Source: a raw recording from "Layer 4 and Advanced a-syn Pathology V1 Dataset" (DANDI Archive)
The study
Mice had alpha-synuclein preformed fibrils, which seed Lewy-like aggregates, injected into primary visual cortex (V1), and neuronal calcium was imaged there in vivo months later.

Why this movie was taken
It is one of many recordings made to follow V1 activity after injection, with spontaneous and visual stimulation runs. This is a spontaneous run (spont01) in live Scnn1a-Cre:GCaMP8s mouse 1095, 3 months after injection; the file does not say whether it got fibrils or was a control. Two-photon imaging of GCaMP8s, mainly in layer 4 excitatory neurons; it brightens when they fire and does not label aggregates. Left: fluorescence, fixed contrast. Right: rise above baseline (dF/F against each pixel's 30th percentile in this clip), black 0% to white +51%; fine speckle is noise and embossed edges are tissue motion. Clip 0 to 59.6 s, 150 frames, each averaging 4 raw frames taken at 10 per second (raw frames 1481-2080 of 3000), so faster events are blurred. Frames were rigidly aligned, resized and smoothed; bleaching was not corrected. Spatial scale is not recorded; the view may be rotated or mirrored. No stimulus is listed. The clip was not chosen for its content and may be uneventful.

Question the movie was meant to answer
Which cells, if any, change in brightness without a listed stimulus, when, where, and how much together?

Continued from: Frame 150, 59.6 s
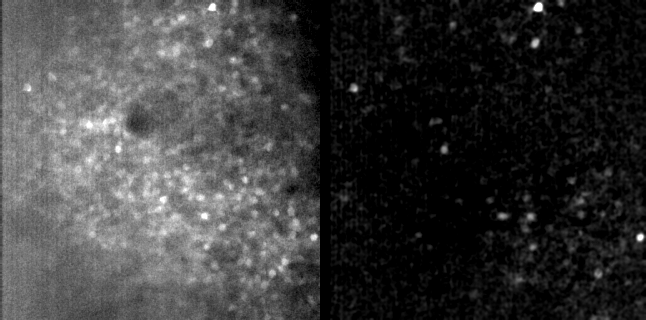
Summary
Layer 4 excitatory neurons of visual cortex receive thalamic input and excite one another, while inhibition, unlabelled here, normally keeps their firing sparse. Spikes admit calcium, GCaMP8s brightens, and it dims as calcium is cleared. Without a listed stimulus, this network stayed mostly quiet but never fully silent.

Small, changing sets of cells were active from 0 to 19 s, with repeated firing in a few neurons between 10 and 15 s. Signal then fell across labelled tissue from 19.6 to 20.8 s. Local groups followed: a compact one at 24.8 s, partly reactivated at 27.2 s, a stepwise one at 34.0 to 34.4 s, and one reaching from the dense cells to the vessel at 38.4 s. Weak co-activity was broadest at 40.0 s. Afterwards separate neurons dominated, with smaller sets at 44.8, 51.6, 54.8 and 58.4 s, a second brief field-wide dip at 52.0 s, and a strong upper-edge burst at 58.8 to 59.6 s. Shared thalamic or recurrent drive probably links the groups loosely, but neither source was measured.

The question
The movie answers this partly. Individual somata clearly rise without a listed stimulus: dense-region cells at 24.8 s, a dense-region cluster and a bright corner pair at 34.4 s, widely spaced cells at 44.8 to 45.2 s, and upper-edge and far-edge neurons at 59.6 s. Of 186 somata followed, about six at a time stood more than 15% above their surroundings, and never more than 15.

Co-activity is local and weak. At most eight somata rose strongly in the same 0.4 s step (at 24.8, 27.2, 38.4, 40.0 and 58.4 s), no more than expected when each cell's trace is shifted in time at random. Only the broad, faint rise at 40.0 s (36 somata above 10%, against a chance limit of 24) clearly exceeded that, and movement contributed to it. Pairwise correlations averaged roughly 0.01 to 0.03 beyond the closest neighbours, small but above chance. The haze between cells, probably mostly dendrites and axons, rose and fell more together than the somata did, following labelled tissue and largely sparing the cell-poor margin.

Exact synchrony is unresolved, because 0.4 s averages hide spike order. Movement and focus shifts make weak rises insecure, and steadily active cells could be missed by the baseline. Fibril effects cannot be judged.

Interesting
First, some sets recur. The cell beside and the cell just below the vessel rise together at 17.2 and 38.4 s; at least four dense-region cells are shared by the 24.8 and 27.2 s groups; and the same upper-edge pair flares at 40.8 and 59.2 s. They may belong to reusable ensembles. Confidence is low to moderate with so few repeats; cell tracking over the full recording with time-shuffled traces would test this.

Second, the field-wide dips, up to 12 to 15% among dense somata but about 6% in cell-poor tissue at 19.6 s, may be pauses in population firing. Confidence is low to moderate, because a brief loss of excitation light or focus would also dim labelled tissue; a calcium-insensitive label imaged alongside, or a local field potential recording, would separate these.

Third, some neurons stay bright for seconds, such as the far-side cell at 10 to 14 s and a dense-region cell at 44.8 to 46.8 s. As GCaMP8s has a half-decay near 0.2 s in mouse brain [PMC10060165], repeated spiking is likely, with moderate confidence; slow clearance or buffering by the indicator could contribute. The upper-edge neuron's processes, clear at 59.2 s and faint at 40.8 s, appear when its soma is brightest, so dendritic calcium is likely. Rapid multi-plane imaging with a static structural label would test it.

